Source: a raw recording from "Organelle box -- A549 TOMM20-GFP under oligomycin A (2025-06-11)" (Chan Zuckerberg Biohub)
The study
Live uninfected A549 human lung adenocarcinoma cells, endogenously GFP-tagged at TOMM20 (mitochondrial outer membrane), were given oligomycin A (0.5 or 5 µM), which blocks mitochondrial ATP synthase, or DMSO vehicle. Filming began 3 or 21 h after treatment, with 9 fields per condition.

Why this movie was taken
It is one field of the DMSO control for the 3 h start, for comparison with the oligomycin wells; it was not chosen for what it shows. Top left: TOMM20-GFP. Top right: brightfield, one plane. Bottom left: nuclear stain. Bottom right: merge, GFP green and nuclei magenta. There are only 3 frames, at 3, 4 and 5 h after treatment; 0.349 µm per pixel. Spinning-disk confocal; GFP is a maximum projection that may not span the full cell depth. Fluorescence is reduced in size, with gamma 0.7 and fixed contrast; the brightest parts can saturate. Bleaching, drift and focus are uncorrected. Cells can move, divide or detach unseen between frames, and fields of one well may overlap.

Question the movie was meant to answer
What do the mitochondria, nuclei and overall shape of vehicle-treated cells look like, and does anything change across the three hourly frames?

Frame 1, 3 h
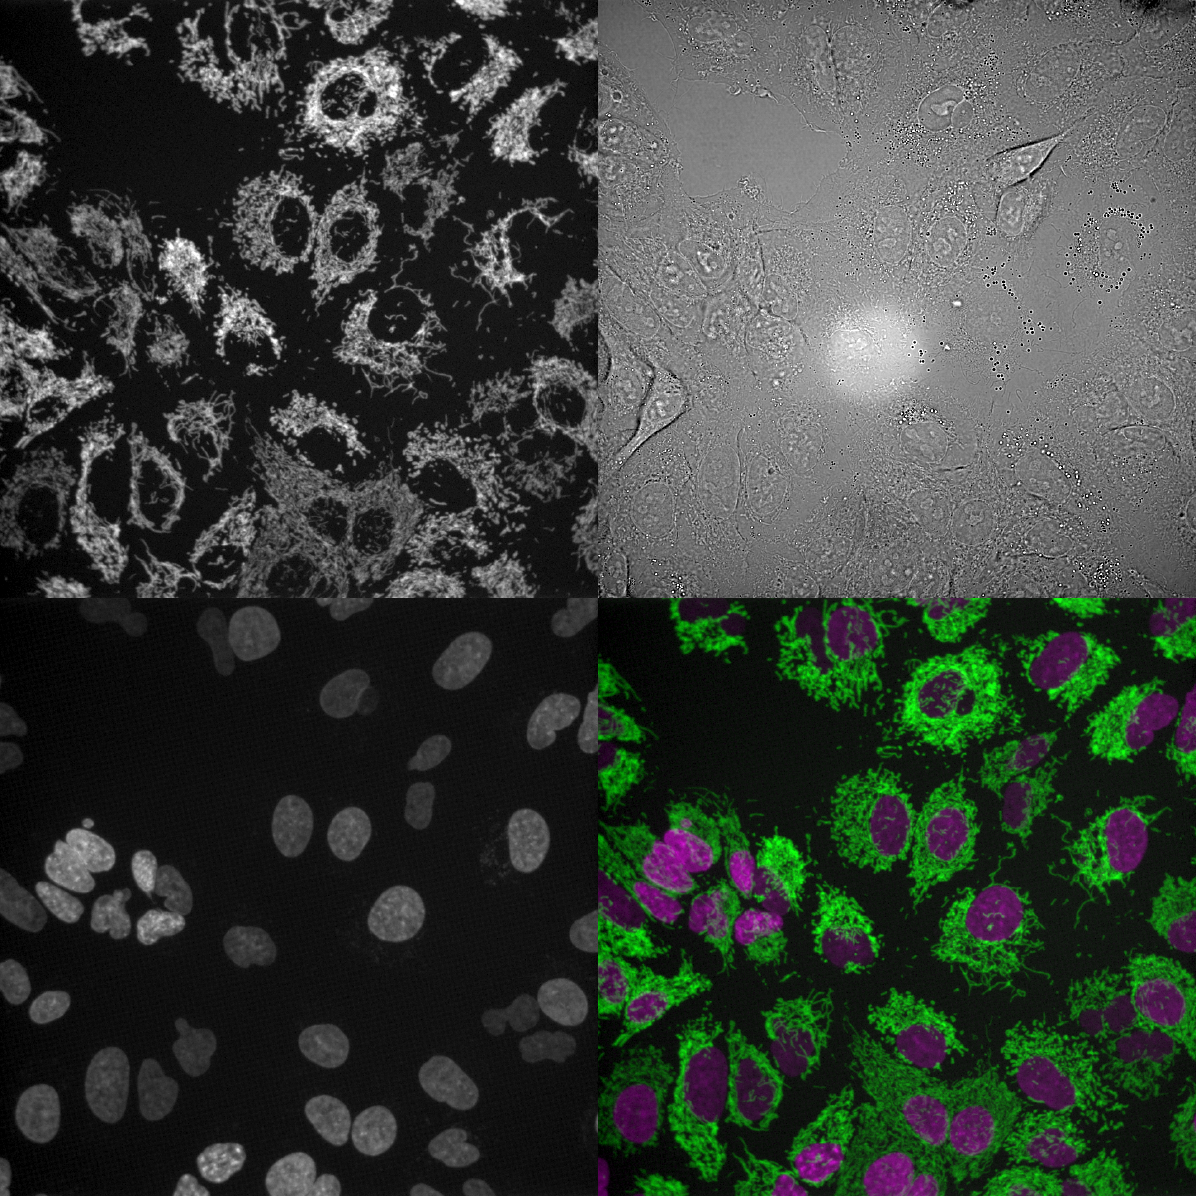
These A549 cells, derived from lung adenocarcinoma, carry GFP on TOMM20, a receptor of the outer-membrane import complex, so the signal maps where mitochondria are and how they are shaped, not how much ATP they make. Normally, respiration pumps protons across the inner membrane and ATP synthase uses the gradient, while fusion, fission and transport along microtubules keep remodelling the network. Oligomycin blocks the synthase; in HepG2 cells this raises membrane potential and increases fragmented mitochondria (PMC10247858). These cells received only DMSO, so they set the baseline.

At 3 h, most cells are flat, spread and in interphase, with no clear mitotic figures. Their mitochondria crowd around the nucleus as mixed short rods and branching tubules, and some cells send long threads outward, so short mitochondria alone would not indicate drug action. TOMM20 signal differs between neighbours, perhaps through expression, mitochondrial mass or cell thickness. Threads crossing nuclei lie above or below them, merged by projection.

The population is uneven. Many nuclei are smooth ovals, but lobed, notched or dumbbell-shaped ones occur across the field, several of them dim. One crowded cluster stands out because most of its nuclei take more stain, and two of these lie pressed together. A few cells are narrow and spindle-shaped. Dark granules around some nuclei are probably lipid droplets or other vesicles. One frame cannot show whether the irregular cells are stressed or simply part of this line's variability.

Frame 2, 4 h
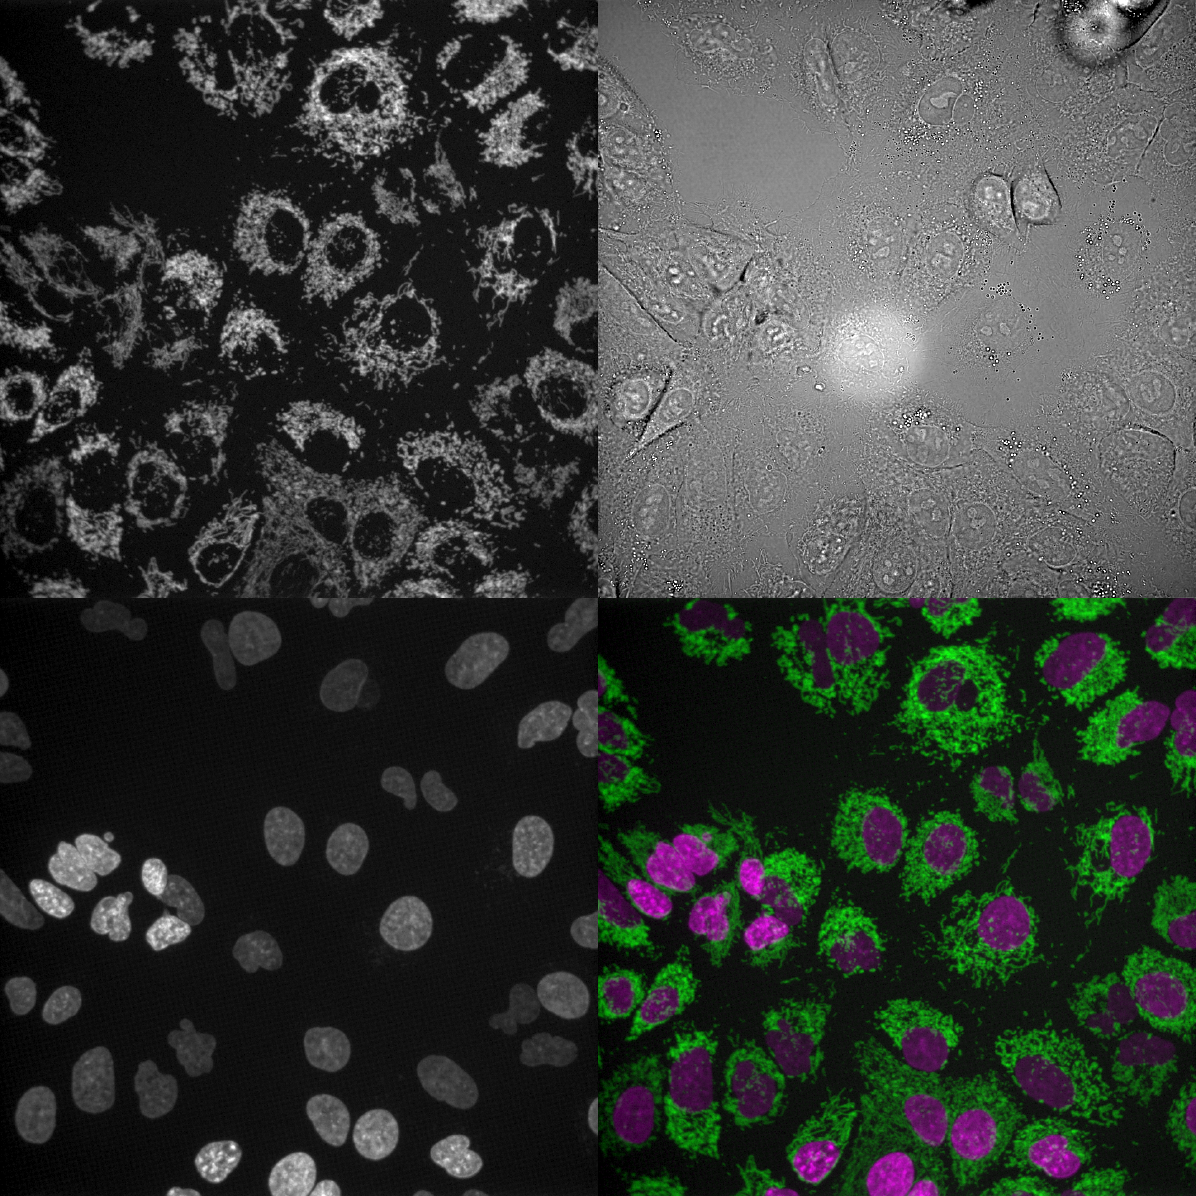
Even without oligomycin, the mitochondrial network remodels within the hour. In several cells the long threads seen at 3 h have given way to shorter rods and dots, most clearly in the large round-nucleus cell near the centre, where the median separate mitochondrion falls from about 2.4 to 1.9 µm, though many tubules remain. Fission outpacing fusion is the likeliest explanation, perhaps prompted by imaging light or handling; threads retracting could also contribute, while defocus is unlikely because fine detail stays sharp. With no untreated comparison here, DMSO's part cannot be judged, and TOMM20 does not report membrane potential. TOMM20 signal also falls by roughly a fifth across the field, probably through bleaching, so dimming in one cell says little about its mitochondria.

Cell shape is also dynamic. The narrow pair above the centre has drawn in its processes and now sits side by side, rounder, with indented interphase nuclei. The spindle cells beside the crowded cluster are shortening too, and edges within the cluster stand out more sharply, as if its cells are thickening. Actomyosin contraction and changing adhesions probably drive this.

Nuclei begin to brighten before they shrink. In the cluster and among flat cells near the lower edge, several take up 1.3 to 2.8 times more stain with little change in area, so the dye is probably entering faster or being exported less, rather than chromatin merely compacting. The lobed nuclei and small satellite body persist without further fragmentation. Most nuclei barely move, and no mitotic figures are evident.

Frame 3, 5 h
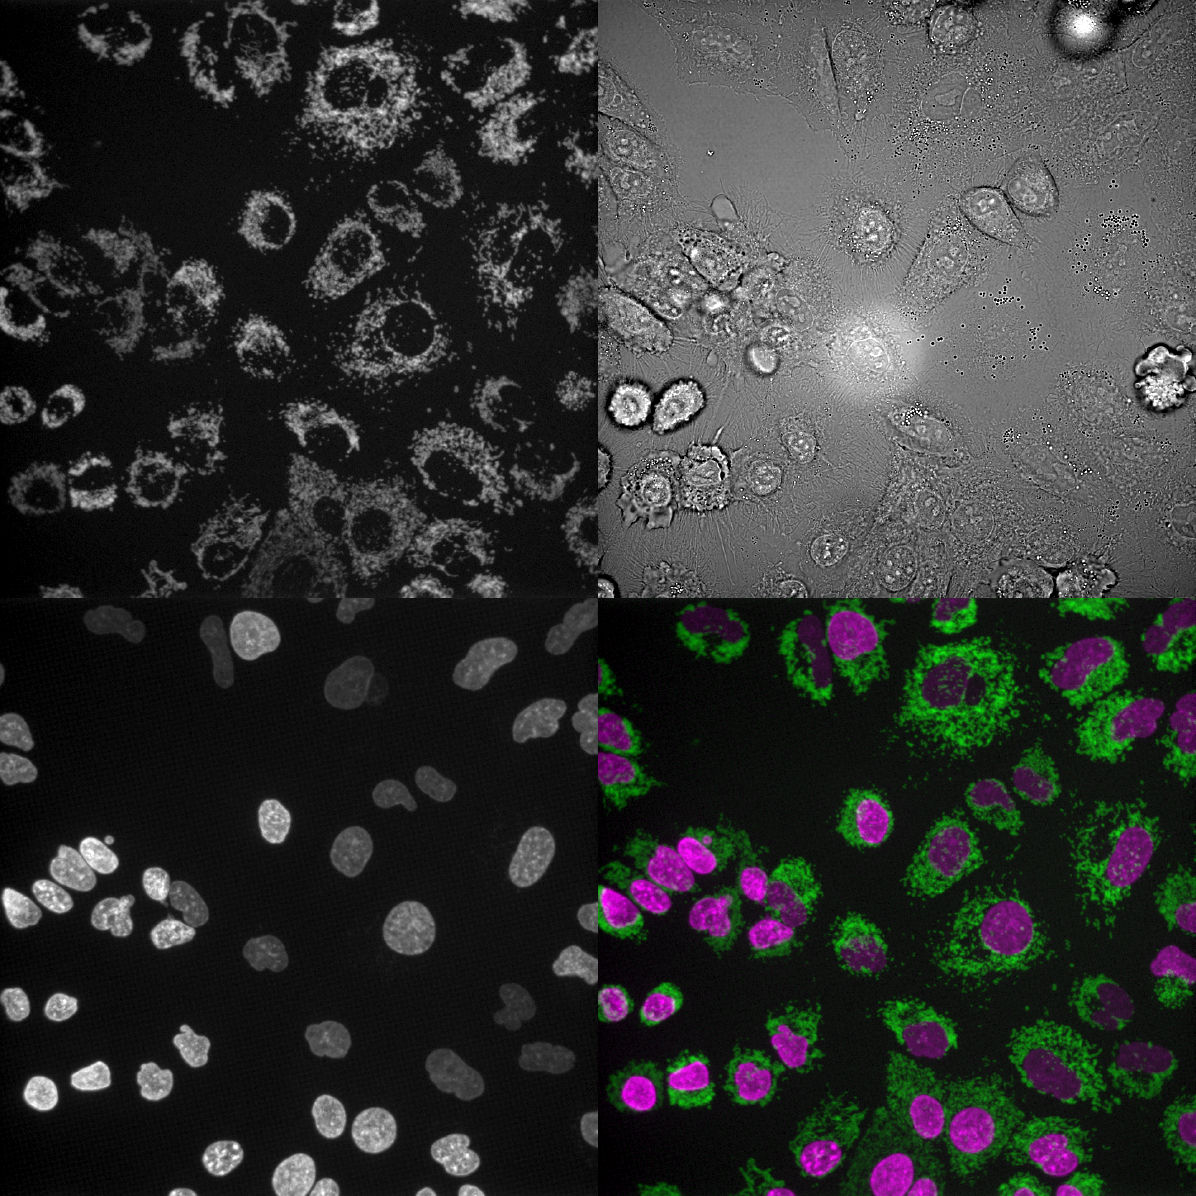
Many of these vehicle-treated cells are now contracting. Near the crowded cluster, previously spread cells have pulled in, leaving fine retraction fibres, and their mitochondria have gathered tightly around the nucleus. Actomyosin tension probably now outweighs adhesion. The same response appears elsewhere: an isolated cell near the centre rounds within a halo of fibres, cells at the lower edge retract and bulge, and at the far edge a cell, probably one that lay flat at 4 h, is blebbing heavily with its mitochondria reduced to dots. Clear blisters about 9 to 11 µm across protrude from the cluster, suggesting membrane detached from the cortex and filled with fluid.

Contracting cells' nuclei are smaller and brighter; several lose a third to over half of their projected area while their mean stain rises three- to fivefold. Total stain per nucleus also rises about two- to threefold in most of these, so extra dye uptake or failing dye export probably accompanies compaction. One nucleus near the upper edge brightens threefold while losing only about an eighth of its area, its cell still spread. The nuclei keep interphase texture without condensed chromosomes, so this is not mitotic rounding; nor do they fragment, so stress or early death is possible but apoptosis is unproven.

Many cells that stay spread, including the large round-nucleus cell, have still more dotted mitochondria (median about 1.4 µm there), supporting continuing fission. Without oligomycin, light exposure, nuclear dye, handling or DMSO could contribute, so similar changes in drug wells need not mean synthase inhibition.

The two nuclei pressed together in the cluster now lie apart, the outer one smaller and brighter, so overlap explains part of that cluster's irregular outline.

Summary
Mitochondria in these A549 cells form a network shaped by fission, fusion and transport along microtubules, while actomyosin tension and adhesion set how far each cell spreads. TOMM20-GFP shows the position and shape of the mitochondria, not ATP production or membrane potential. At 3 h, most cells are flat interphase cells with oval or lobed nuclei, mixed rods and branching tubules, and some long peripheral threads; a crowded cluster has brighter nuclei. By 4 h, the network is shorter and more dotted in several cells, probably because fission outpaces fusion, a narrow pair has drawn in its processes, and several nuclei already take up more stain without shrinking. By 5 h, many cells around the cluster, and others at the centre and edges, have contracted, leaving retraction fibres, with mitochondria packed around smaller, brighter nuclei; one cell at the far edge blebs heavily and clear blisters rise from the cluster. Elsewhere many cells stay spread, but their mitochondria are mostly dots and short rods. No mitotic figure or clear nuclear fragmentation appears. The population is therefore probably under growing stress, of unknown cause.

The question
Vehicle-treated cells do change. The 3 h frame gives the best baseline: spread cells, oval to lobed nuclei and a partly tubular network. The 4 h frame shows mitochondrial shortening, early nuclear brightening and modest shape changes; the 5 h frame shows widespread contraction, perinuclear mitochondria and compact, brighter nuclei, strongest around the crowded cluster. Median nuclear area among tracked nuclei falls from about 205 to 160 µm², nearly all of it after 4 h. The movie answers the descriptive question clearly, but only partly as a baseline: one field with three frames cannot separate light, dye, handling or DMSO effects, nor show whether contracted cells recover or die. Other vehicle fields differ: one in this well contracts even more widely, while another in this well and one starting at 21 h stay mostly spread. TOMM20 signal falls by about 40% here, probably partly through bleaching, but detail stays sharp, so neither bleaching nor overall defocus explains the shorter mitochondria.

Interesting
1. Contraction is patchy: it is densest around the crowded cluster but also strikes an isolated central cell and cells at the edges, beside neighbours that stay flat. Cells might differ in adhesion, dye load or light sensitivity, and neighbours might share a mechanical or secreted signal. The pattern is clear, the cause a guess. Faster imaging, density-matched fields, undyed and unilluminated fields, and a ROCK inhibitor would test it.

2. Mitochondria also shorten in cells that never contract, such as the large round-nucleus cell, where the median falls from about 2.4 to 1.4 µm, so shortening does not require rounding and may be an earlier response. Similar shortening during filming in a vehicle field started at 21 h fits an effect of imaging better than of time in DMSO. I am moderately sure. Varying light dose and dye, with a DRP1 inhibition arm and z-stacks, would test this.

3. One large spread cell keeps a faint second DNA-stained body beside its nucleus in all three frames, and mitochondria are sparse over both. It could be a large micronucleus, a nuclear lobe or an overlapping nucleus. Its persistence is fairly clear, its identity uncertain; z-stacks with lamin staining and DNA quantification would decide.

